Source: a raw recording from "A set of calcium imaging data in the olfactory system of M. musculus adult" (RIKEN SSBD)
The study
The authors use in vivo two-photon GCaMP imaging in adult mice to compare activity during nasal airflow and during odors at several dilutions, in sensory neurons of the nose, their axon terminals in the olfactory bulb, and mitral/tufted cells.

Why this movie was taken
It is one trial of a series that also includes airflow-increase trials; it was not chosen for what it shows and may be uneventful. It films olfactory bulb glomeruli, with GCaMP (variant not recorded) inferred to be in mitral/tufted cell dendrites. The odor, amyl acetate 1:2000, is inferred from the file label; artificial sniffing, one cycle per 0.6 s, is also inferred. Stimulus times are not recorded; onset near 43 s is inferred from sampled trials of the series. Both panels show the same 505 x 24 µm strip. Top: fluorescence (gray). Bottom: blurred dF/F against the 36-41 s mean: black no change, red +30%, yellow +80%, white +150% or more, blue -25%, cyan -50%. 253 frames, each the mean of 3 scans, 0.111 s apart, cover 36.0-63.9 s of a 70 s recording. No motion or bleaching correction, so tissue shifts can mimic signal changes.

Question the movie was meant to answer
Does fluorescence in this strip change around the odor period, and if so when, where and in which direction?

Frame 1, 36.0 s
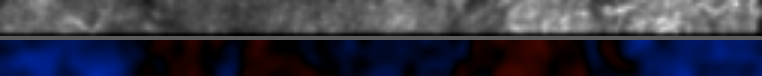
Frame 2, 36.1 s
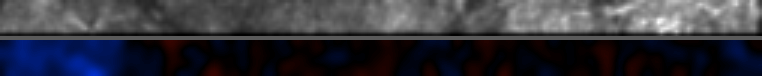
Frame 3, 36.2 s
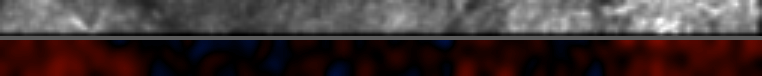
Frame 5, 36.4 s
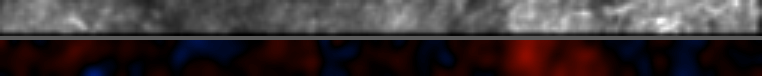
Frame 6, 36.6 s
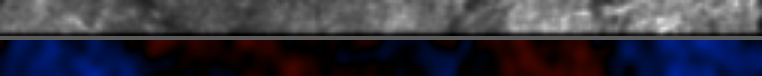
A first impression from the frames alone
The neuropil called near-baseline may cycle out of phase with the dim end. Seen in sampled frames: when the dim end is high (36.2, 40.0, 41.1, 42.3, 47.1, 49.5, 51.9, 54.3 s) this region is near zero or slightly below its mean; when the dim end is low or in its trough (36.0, 36.6, 40.8, 46.3, 51.1, 53.5, 63.0 s) it is slightly above. The notes describe it only as staying around its mean after 45 s. Changes are only a few percent and 38.3 s is an exception, so this is a pattern to test. Inference: a glomerulus driven half a sniff later (for example in the opposite flow direction), or tufts inhibited while the neighbour is active, could give this. If real, a flat average hides a sniff response of opposite phase.

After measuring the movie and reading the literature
A quiet bulb patch cycles opposite its neighbour
In one mouse olfactory bulb strip, a patch that looks nearly flat on average brightens and dims by a few percent with each artificial sniff, roughly opposite to the region beside it, though focus movement could not be ruled out.

Three tests that would settle the cause cannot be run here: a structural channel for focus motion, an airflow trace for inhalation timing, and a recording of input or cell type. What follows is therefore firm about a rhythm in one patch and tentative about its origin.

The first reader suspected that the neuropil beside the dim end cycles against it. It does. In the odor movie the patch opposes the dim end in 36 of 36 sniff cycles, before, during and after the odor; the mid neuropil opposes it in none of the 20 cycles before and after. The patch has its spectral peak at the sniff period, 354 times background. The phase difference is close to 180 deg before and after, and 140-155 deg during, mainly because the dim end moves.

The cycle is small, 2-4% against 17-21% in the dim end. It grows during the odor, from 1.96 to 3.86%, and falls back to 2.56% (permutation p<0.001 and 0.007). This may not be an odor effect: in the airflow trial it also grows, to 2.59% after the step.

That trial, apparently of the same field, repeats the opposition in 31 of 36 cycles, but unevenly: 33 of 36 in the left part and only 21 of 36 in the right. The two parts may be different glomeruli. It also argues against detector crosstalk, because the dim end's cycle collapses to under 3% while the patch continues at 1.9%. In-plane motion is too small, and frame averaging and gamma decoding cannot invert the cycle. Focus motion remains possible: sharpness varies with the sniff and correlates with the patch, although the opposition mostly survives its removal.

A local calcium signal in one or two glomeruli is the best reading (inference). Suppression at the neighbours' active phase is the leading cause, since the mean falls during raised airflow, but the evidence is mixed: the dim end falls too, mid also rises after odor, and the patch's odor-period cycle grows without a lower mean. Late excitation explains this last fact equally well.

Phasic suppression of mitral and tufted cells by inhaled air is already published (PMC6597857). What remains new is modest: one patch of neuropil, nearly flat on average, with a sniff rhythm roughly opposite its neighbour. The probable source paper, Iwata et al. 2017 (cited), was not available, and it may already show such phases. Replicate odor trials with airflow timing and a structural channel would decide whether the amplitude change is real odor coding.

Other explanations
1. Excitation about half a sniff later: about 0.35. For: near-sinusoidal cycle that grows during odor with no fall in mean. Against: mean falls with airflow. Undecidable without airflow timing.
2. Focus (axial) motion: about 0.12; cannot be excluded without a structural channel. For: a sharpness index correlates with the patch (r -0.14 to -0.56), and sniff-locked sharpness change exists across the strip (6-7%). Against: that index also tracks the dim end (r 0.13-0.72), and removing it leaves partial r with the dim end of -0.50, -0.71, -0.59 (odor) and -0.32, -0.58 (airflow before/after). During airflow the partial r is only -0.10, when the dim end hardly cycles.
3. Crosstalk or undershoot from the dim end: <0.03. In airflow the dim end's cycle falls from 17 to 2.8% while the patch goes from 1.3 to 1.9%; clock phase is kept while the dim end's moves. A weighted inverted sum of dim and thread-like ends fits parts of the data (R2 0.26-0.75), but its weights change between windows, dim-end weight even changing sign.
4. Common subtraction or display scaling: <0.02. Mid is flat while the patch cycles; septa are in phase.
5. In-plane motion: <0.03. Locked shift in the patch is at most 0.08 px (0.13 px for the whole strip in airflow); 0.3 px changes either part by at most 0.25%. Gradients explain 7-20% of the map's spatial variance.
6. Heartbeat alias: needs energy at 7.37 Hz or another alias frequency locked to the sniff clock; unlikely.

Data processing: the 3-scan mean attenuates the 0.6 s cycle by only 5% and cannot invert it; gamma 1.0 or 1.25 gives nearly the same counts (whole patch in airflow 32/36 or 31/36); no clipping in the patch. Excerpting 36-64 s does not create a cycle. Smoothing near the dim end adds in-phase signal (x 135-150), which works against antiphase.

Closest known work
Nearest: PMC6597857 (opened; Short & Wachowiak 2019). Same: GCaMP imaging with artificial inhalation; mitral and superficial tufted cells show phasic suppression linked to inhaled clean air (21/231 and 2/89 cells), one cell alike in air and odor. Differs: scattered cell bodies at 0.25 Hz. Left as new: a patch of neuropil at 1.67 Hz, roughly opposite its neighbour through an odor trial.
PMC8059884 (opened): suppressive M/T glomerular signals mostly accompany reduced glutamate input. Differs: slow odor suppression.
PMC7378796 (opened): M and T cells prefer different sniff phases. Differs: cell types, natural breathing.
PMC3610170 (opened): sniff modulation in M/T glomeruli; no antiphase case in passages read.
PMC13116878 (opened): uneven basal and airflow-driven glomerular activity; no sniff-phase result in passages read.
Not opened: Iwata 2017, Fukunaga 2012, Economo 2016.

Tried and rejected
- Tested and rejected as full explanations: dim-end crosstalk, common subtraction, duplicate frames, clipping, gamma decoding, in-plane motion.
- "Patch phase shifts during odor": rejected; the reference moved.
- "Antiphase repeats in the whole patch under airflow": narrowed to the left part; right part 21/36 cycles, phase -90 deg during airflow, p=0.13 before.
- "Rebound marks an inhibited patch": weakened; mid also rises after odor.
- "Doubling is an odor effect": weakened by the rise in the airflow trial.
- In the odor period the dim-end difference is 140-155 deg, not 180.
- First motion script failed on a software argument, rerun in a check. Last search was refused, so the literature search is incomplete.

